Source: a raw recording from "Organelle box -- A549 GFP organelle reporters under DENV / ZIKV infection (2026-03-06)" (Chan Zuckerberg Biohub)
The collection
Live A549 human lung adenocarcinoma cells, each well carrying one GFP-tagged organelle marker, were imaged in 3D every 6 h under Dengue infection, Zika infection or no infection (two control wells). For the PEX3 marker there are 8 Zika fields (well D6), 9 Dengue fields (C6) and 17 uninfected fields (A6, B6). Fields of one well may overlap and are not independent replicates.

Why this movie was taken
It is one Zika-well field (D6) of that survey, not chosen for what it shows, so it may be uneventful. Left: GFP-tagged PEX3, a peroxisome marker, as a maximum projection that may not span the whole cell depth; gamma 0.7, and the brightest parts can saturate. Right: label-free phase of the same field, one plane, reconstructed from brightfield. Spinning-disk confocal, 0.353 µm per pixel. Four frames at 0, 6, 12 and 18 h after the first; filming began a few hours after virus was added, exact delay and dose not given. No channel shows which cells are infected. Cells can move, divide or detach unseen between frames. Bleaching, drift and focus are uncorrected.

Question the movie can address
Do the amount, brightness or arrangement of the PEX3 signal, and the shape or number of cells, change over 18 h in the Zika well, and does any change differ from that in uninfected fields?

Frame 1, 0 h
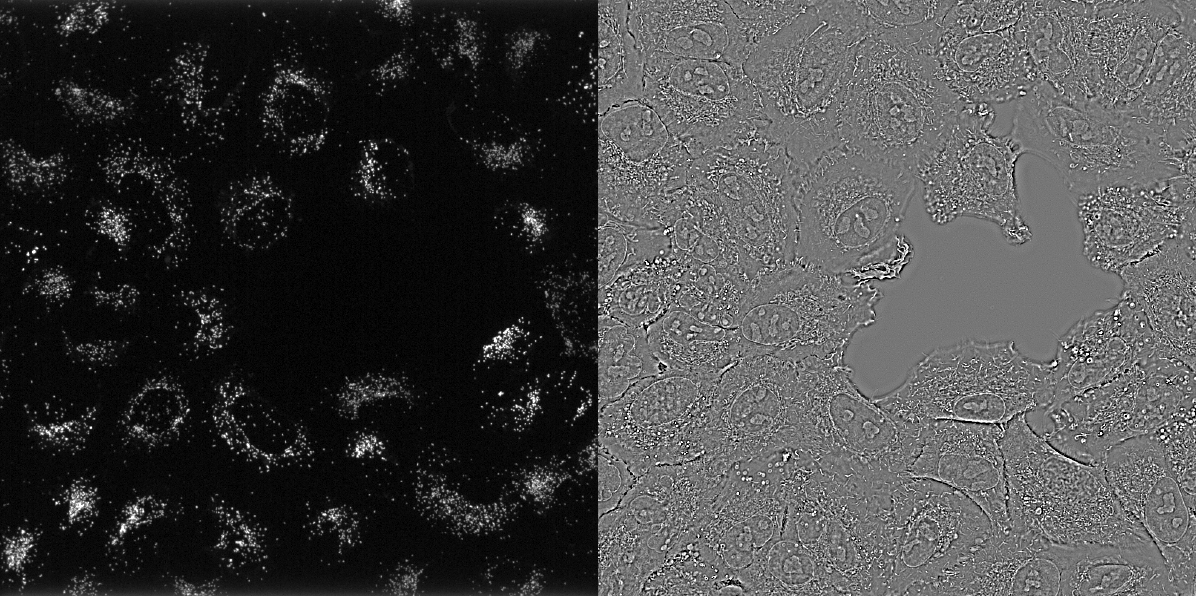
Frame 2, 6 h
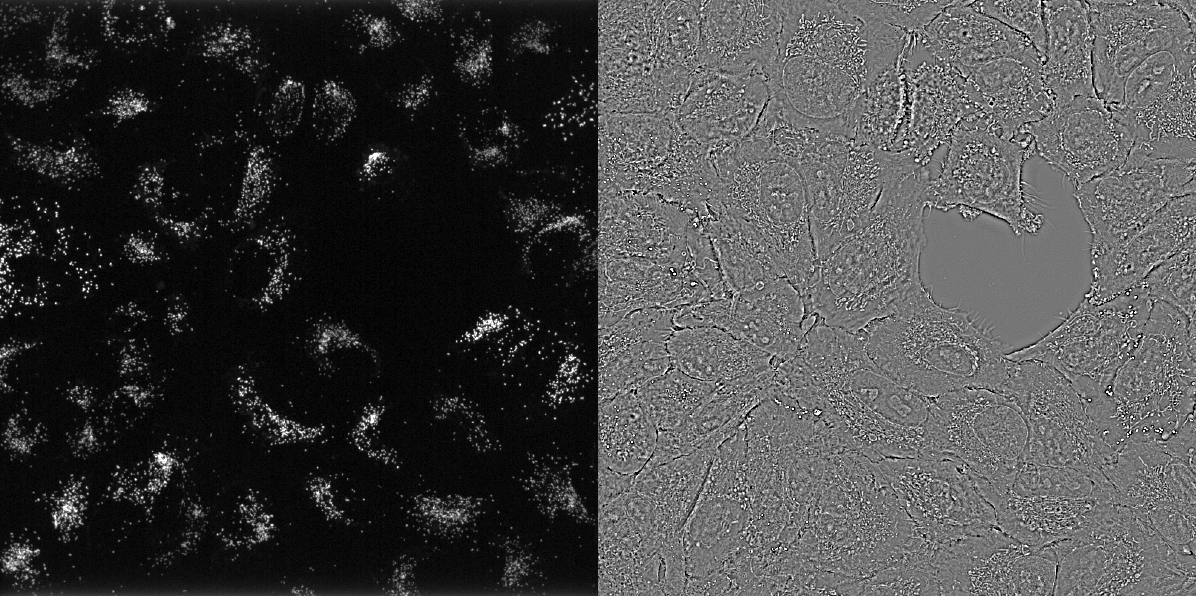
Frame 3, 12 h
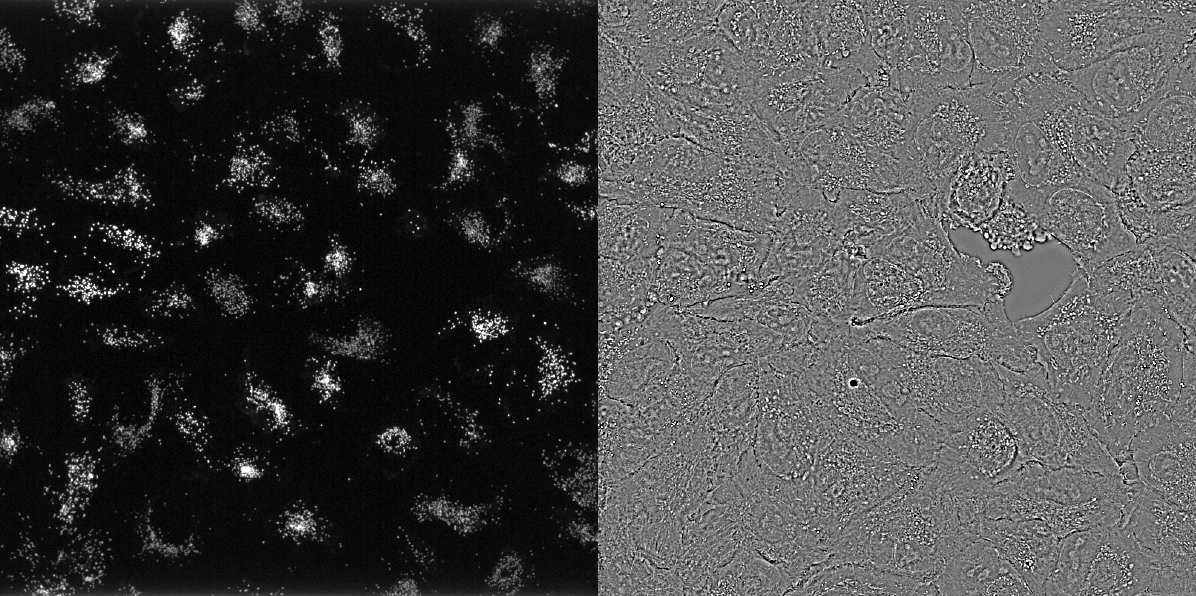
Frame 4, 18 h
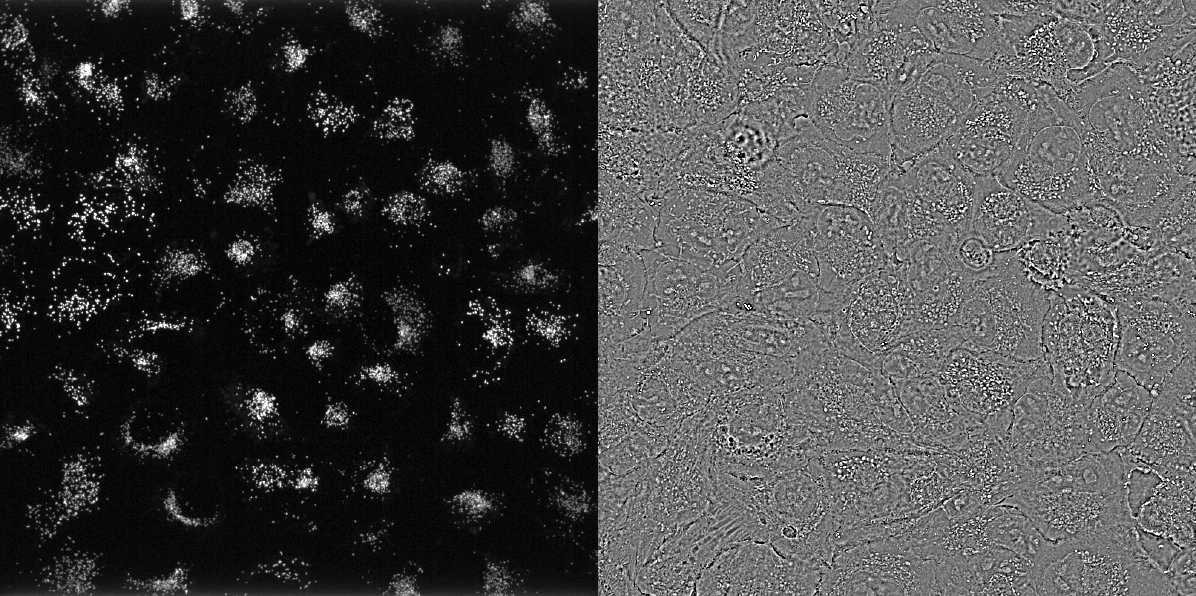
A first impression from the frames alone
Coarse round granules replace fine threads beside the nucleus, while peroxisomes stay intact. Frames: thread-like organelles fanning from many nuclei at 0 h give way by 18 h to round granules packed around the nucleus, without loss of discrete PEX3 puncta. Earlier comparison in these notes: granules per cell area rose 34% here and 75% in another Zika field, but fell in four uninfected fields. Inference: mitochondria may fragment or swell, or vesicles and lipid droplets may build up, before peroxisomes are lost. Known: Zika can fragment mitochondria and gather ER beside the nucleus. The Zika sheets were denser from the start and all come from one well, so crowding or a well effect could explain the change.

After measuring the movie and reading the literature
Threads become grains beside nuclei under Zika
Over 18 hours in two fields of one Zika-virus well, thread-like structures beside the nucleus of many lung cells gave way to coarse grains while peroxisomes stayed visible and drew together, a change not seen in four uninfected fields; what the grains are was not tested.

No stain shows what the grains are or which cells are infected, and all Zika fields come from one well. What follows is a change seen in two Zika fields; its cause is inferred.

At the start of filming, many A549 cells here have fine threads spreading from the nucleus. Threads and loops remain at 6 h, short rods and grains appear at 12 h, and by 18 h many cells in the centre and right carry a cluster of coarse grains beside the nucleus. A second field of the well looks alike. Three uninfected and one Dengue field viewed at 18 h mostly keep finer texture.

Of shuffled patches at 18 h, 4 of 7 Zika and 1 of 18 uninfected showed clear coarse grains. A blob detector tuned on those scores rose in 2 of 2 Zika fields (31%, 43%) and fell in 4 of 4 uninfected ones (30-46%); the gap holds in confluent areas. Several results weaken this. The main field's patch score moved only from 1.0 to 1.6. Equalising contrast cuts the Zika rise to 5-7%. Cruder shape and texture measures did not separate conditions, and thread-like objects rose in Zika. Grain count did not rise in Dengue.

Crowding is a poor sole cause, since uninfected sheets filled in while blobs fell. Plain defocus lowers contrast, which rose here, though sharpness did fall somewhat. A well effect remains open. The grains are in a single phase plane, so projection did not make them.

PEX3 puncta held steady in this movie (72.0 to 72.7 per 1000 µm2), but fell 19% in the second Zika field and 29% in Dengue. PEX3 also drew together in 2 of 2 Zika and 1 of 1 Dengue fields, around a centre with weaker phase texture; two uninfected fields drew together slightly. This is measured in a maximum projection, so changing cell shape may contribute. On overlay, many grains lie around the PEX3 core.

The likeliest reading is mitochondria rounding up around a perinuclear viral zone. The nearest paper opened, PMC7381349, shows Zika turning tubular mitochondria into spheres in retinal cells; another shows it in neural cells. In A549, West Nile and Zika replication sites gather beside the nucleus, and mitochondria condense there with West Nile. Lipid droplets or lysosomes remain possible. Known work reports peroxisome loss by 24-48 h in other cells; peroxisomes gathering into a core was not found in print.

No paper accompanies the data. Its TOMM70 wells, with a viral stain and a second Zika well, would decide.

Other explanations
1. Crowding (15% as sole cause). For: Zika sheets began denser (cell cover 0.91-0.98 vs 0.57-0.70) and no uninfected field reached the same cell-cluster density. Against: uninfected sheets filled in (to 0.75-0.96) while blobs fell; Zika sheets were near-confluent when threaded; gap holds in confluent areas; the Dengue field gathered PEX3 while sparse.
2. Focus or optical plane (10-15%). For: phase is one plane, nucleoli soften after 0 h in this movie, fine/mid sharpness falls in both Zika fields (1.52 to 1.42; 1.56 to 1.45), and blur with contrast restored raises the blob count (437 to 641-789). Against: plain blur lowers contrast and count, whereas Zika contrast rose; nucleoli are sharp at 18 h in ZIKV_3.
3. Effect of well D6 (15-20%): not excluded for the grains.
4. Lipid droplets, lysosomes or vacuoles as the grains (35-40%). For: round, high contrast, bright droplets exist at 0 h. Against: rods at 12 h; lipid droplets fell in Zika-infected Huh-7.
5. Peroxisomes as the grains (<5%): no zero-shift match, with the caveat that PEX3 is a maximum projection.

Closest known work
Nearest: PMC7381349 (opened, passages): Zika, RPE cells, 48 h, TOM20: tubular mitochondria become small spheres in about 54% of cells; lipid droplets fall in Huh-7. Same shape change; differs in cell type, fixed stain, later time.
PMC7785723 (opened, passages): Zika, neural stem cells and SNB-19, 24 h: short rods and swollen puncta. Same shapes; other cells.
PMC13288479 (opened, passages): A549 with West Nile or Zika: replication vesicles gather on one side of the nucleus at the MTOC in a vimentin cage; mitochondria condense there by 30 h (shown for West Nile). Same cells and one-sided layout; no label-free grains or peroxisomes in the passages read.
PMC10754076 (opened, passages): flaviviruses concentrate ER in a perinuclear main compartment; peroxisomes not found in the returned passages.
PMC6678468 (opened, passages): Zika depletes peroxisomes in astrocytes and U251 by 48 h, PEX3 falling from 24 h. Differs: puncta mostly persist here.
PMC11166935 (abstract only): label-free mitochondrial and droplet changes under SARS-CoV-2.
PMC7105029 requested, not available.
Left as new: live label-free timing in A549, and PEX3 gathering into a core; both from few fields.

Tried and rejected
Object-shape counts, wavelength and coherence: did not separate conditions. Phase-blob/PEX3 registration: no zero-shift peak in any movie. Blob count under blur: rises if contrast is restored, falls if not. The first reader's '+34% and +75%' became +31% and +43% in the fields opened (which other Zika field that reader used is unknown).
Could projection, averaging or excerpting produce it? The grains are in one unprojected phase plane, so projection cannot make them, but a different optical slice could. The PEX3 gathering is measured in a maximum projection and could partly reflect cells narrowing or thickening; cluster centres were chosen as PEX3 maxima, the same way in all movies. GFP is gamma-displayed and up to 0.23% of pixels saturate at 18 h in the main movie, which would understate, not create, a bright core. Four frames 6 h apart do not follow the same cells.

